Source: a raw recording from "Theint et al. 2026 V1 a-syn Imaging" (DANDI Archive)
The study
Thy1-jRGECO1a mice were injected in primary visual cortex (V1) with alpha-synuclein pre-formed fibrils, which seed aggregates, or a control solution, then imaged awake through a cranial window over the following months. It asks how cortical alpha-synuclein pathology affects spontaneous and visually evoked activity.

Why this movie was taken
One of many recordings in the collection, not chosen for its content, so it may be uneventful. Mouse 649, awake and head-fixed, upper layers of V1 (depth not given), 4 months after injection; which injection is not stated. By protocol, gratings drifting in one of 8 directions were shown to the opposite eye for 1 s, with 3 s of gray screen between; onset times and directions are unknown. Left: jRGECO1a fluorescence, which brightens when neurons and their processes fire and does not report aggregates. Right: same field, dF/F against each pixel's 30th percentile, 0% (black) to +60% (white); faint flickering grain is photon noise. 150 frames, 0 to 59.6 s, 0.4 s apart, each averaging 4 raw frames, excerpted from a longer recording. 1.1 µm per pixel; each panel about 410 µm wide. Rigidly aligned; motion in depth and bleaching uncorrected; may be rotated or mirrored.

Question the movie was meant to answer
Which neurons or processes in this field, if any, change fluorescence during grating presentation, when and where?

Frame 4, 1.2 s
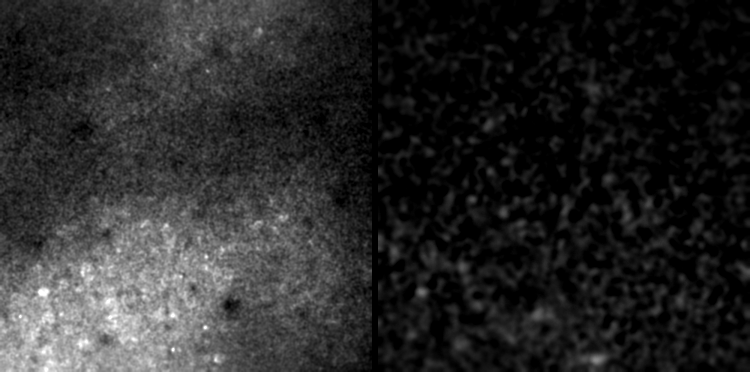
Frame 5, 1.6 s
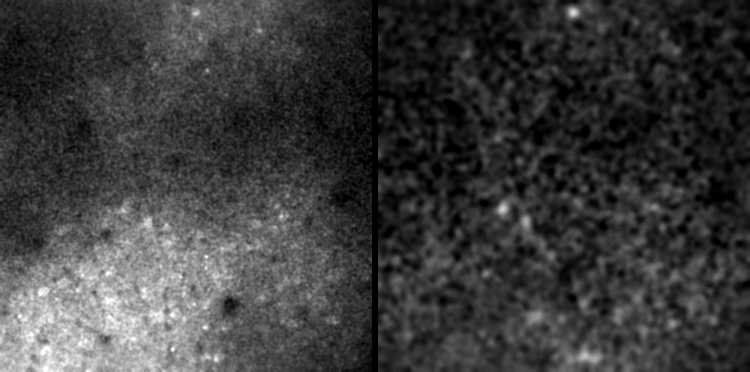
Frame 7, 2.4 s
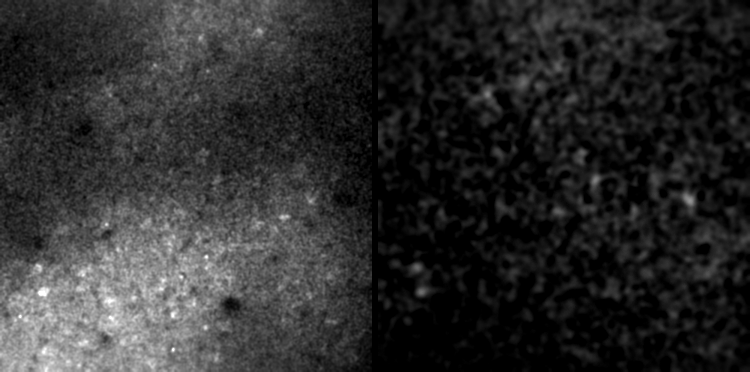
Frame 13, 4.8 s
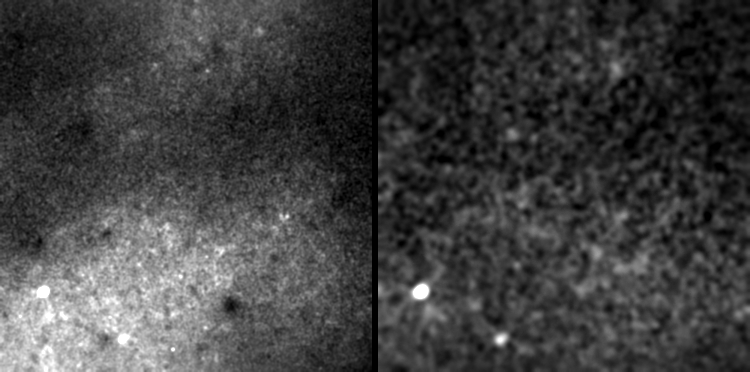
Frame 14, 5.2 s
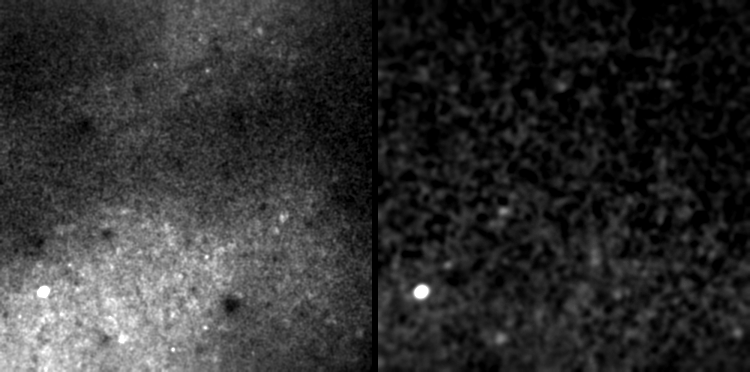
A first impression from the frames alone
One neuron responds in nearly every grating cycle, so it may be barely direction-tuned. The notes record rises 1.2-2.8 s into 14 of 15 4-s cycles. Because the protocol varies among 8 directions, a cell driven in almost every cycle must respond to most of them. Many layer 2/3 pyramidal cells respond to only a few directions. Broad tuning, a luminance or onset response, a stimulus-locked arousal or eye movement, or loss of selectivity with pathology could each explain it. The frames show the recurrence; the grating link and the tuning reading are inference.

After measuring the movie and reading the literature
A neuron answering almost every grating shown
One cell in a mouse's visual cortex brightened in about 13 or 14 of 15 four-second stimulus cycles and was nearly quiet between them, so it probably responds, unequally, to most directions of motion, which is ordinary for a minority of visual cortex neurons.

The test that would settle this, alignment to true grating onsets and directions, cannot be run: the file lacks them. What follows is what the pixels allow.

The first reader saw one cell body near the lower edge brighten in almost every four-second cycle. It does. A sharply bounded soma 12-13 µm across rises in 14 of 15 cycles, 1.2-2.4 s after cycle start. Across analysis settings the count is 13-14 after neuropil subtraction and 12-13 without it, with 0-3 cycles showing a weak off-window rise. Cycle phase explains half its variance against 13% for shuffles. Vessel, static puncta and motion do not follow it. Averaging four raw frames cannot create such a rhythm, and identically processed spontaneous movies have no locked spots.

Is it the gratings? Very probably. Locked spots occur in 4 of 4 grating movies and 0 of 2 spontaneous ones. Response times near a common point of the recording clock are clear in two other movies, loose here, and half a cycle away in the fourth.

Does it respond to most directions? Probably. A narrowly tuned cell would rarely answer 14 of 15 trials; with random order the driven fraction exceeds 0.72 (0.56 at the lowest corrected-to-uncorrected count of 12). Population patterns repeat eight cycles later, as a fixed order of eight directions would give, strongly in two other movies, but only borderline here (family-wise p=0.056) and not with stricter spot selection. If that order holds, seven of eight directions drive the cell.

'Barely tuned' goes too far. Amplitudes range from nothing to 25%, and their variance is 6.7 times frame noise. Whether that variation is direction tuning or trial variability is unresolved: the cell's own eight-cycle repeat is suggestive (r=0.53, p=0.09). An onset response indifferent to direction remains possible. Shared arousal is unlikely (r=-0.001 with other locked spots), although pupil and running are missing.

Nothing here points to alpha-synuclein. The injection is unknown, and comparable cells occur in the other three grating movies: 2, 1 and 5. The cause of the broad response, the cell type and its history are untested. The source paper could not be read. The nearest paper opened, PMC5955581, already reports responsive but untuned neurons as a minority in awake mouse V1, with very variable single trials. This is one ordinary, reliably driven V1 neuron.

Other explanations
1. Direction-independent contrast, luminance or onset response with trial-to-trial variability: about 20%. For: brief rise (2-4 frames) in nearly every cycle; the target's slot repeatability is not significant. Against: weakest cycles 1 and 9 are eight apart, lag-8 r is 0.43-0.60 at every setting. Cannot be separated without stimulus identities.
2. Stimulus-locked arousal, eye movement or running: about 5%. Against: r=-0.001 with other locked spots. For: the whole field is borderline locked (p=0.05). Pupil and running are not available.
3. Light leak, motion or neuropil: under 2%. Against: confined to a soma; vessel and puncta do not follow; count stays at 12-13 at 2 SD even without subtraction.
4. Loss of selectivity from alpha-synuclein pathology: about 3%, untestable because injection is not stated. Not needed: comparable cells occur in two other mice and in this mouse a month earlier, whose injections are also not stated.
5. A broadly tuned interneuron: 5-10%, overlapping with the main explanation; Thy1 lines label mostly pyramidal cells (established knowledge).
6. The first reader's 'barely direction-tuned': not supported as worded, because amplitude is graded (variance ratio 6.7).

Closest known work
Nearest: PMC5955581 (Dechery & MacLean 2018), opened. Same: awake mouse V1 layer 2/3, two-photon, drifting gratings; 3023 of 4535 neurons responsive, 2073 tuned to orientation and 540 to direction, leaving about 400 (my subtraction, assuming no overlap) responsive but untuned; single trials very variable, with occasional strong null-direction responses. Different: 5 s gratings, 12 known directions, no fibrils. Left as new: nothing of substance, only one more example in a fibril/control dataset with unknown group.
PMC6181368 (Thy1-jRGECO1a lines), opened in part: same indicator, 8-direction gratings, OSI like other sensors; anesthetized.
PMC6448874, opened in part: 8 directions; 133 of 488 matched neurons met its two-photon tuning criteria.
PMC3607066, opened in part: low GABA reduces orientation selectivity in V1; a possible mechanism, not tested here.
PMC8643497, opened in part: fibril mice, somatosensory cortex, raised spontaneous and whisking activity; no gratings in the passages read.
PMC4460767 (VIP cells broadly tuned), abstract only. PMC3327881 (Kerlin 2010), not available.

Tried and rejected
Light leak, XY motion and neuropil as causes. Global co-fluctuation. Locking at periods of 9 and 11 frames and after per-cycle shuffles: no spot above threshold in the four movies whose output survived (the last two were cut off).
Against my reading: lag-8 population repeat using only the 13 locked spots in the main movie was 0.01, and in 16235962 -0.03, neither above the null; with 400 spots it was 0.00 in the main movie, single-lag p=0.0085; with onset-aligned slots, same-slot -0.03 against -0.07 in the main movie and -0.08 against -0.08 in 16235962. Half-rise times in the main movie come from only 7 spots and spread about 8 raw frames; in 16236139 and 16235878 some spots fall elsewhere in the cycle, and 16235962 clusters half a cycle away. Assigning slots to angles across movies failed: correlations similar at every shift. Finding the cell at 3 months failed.

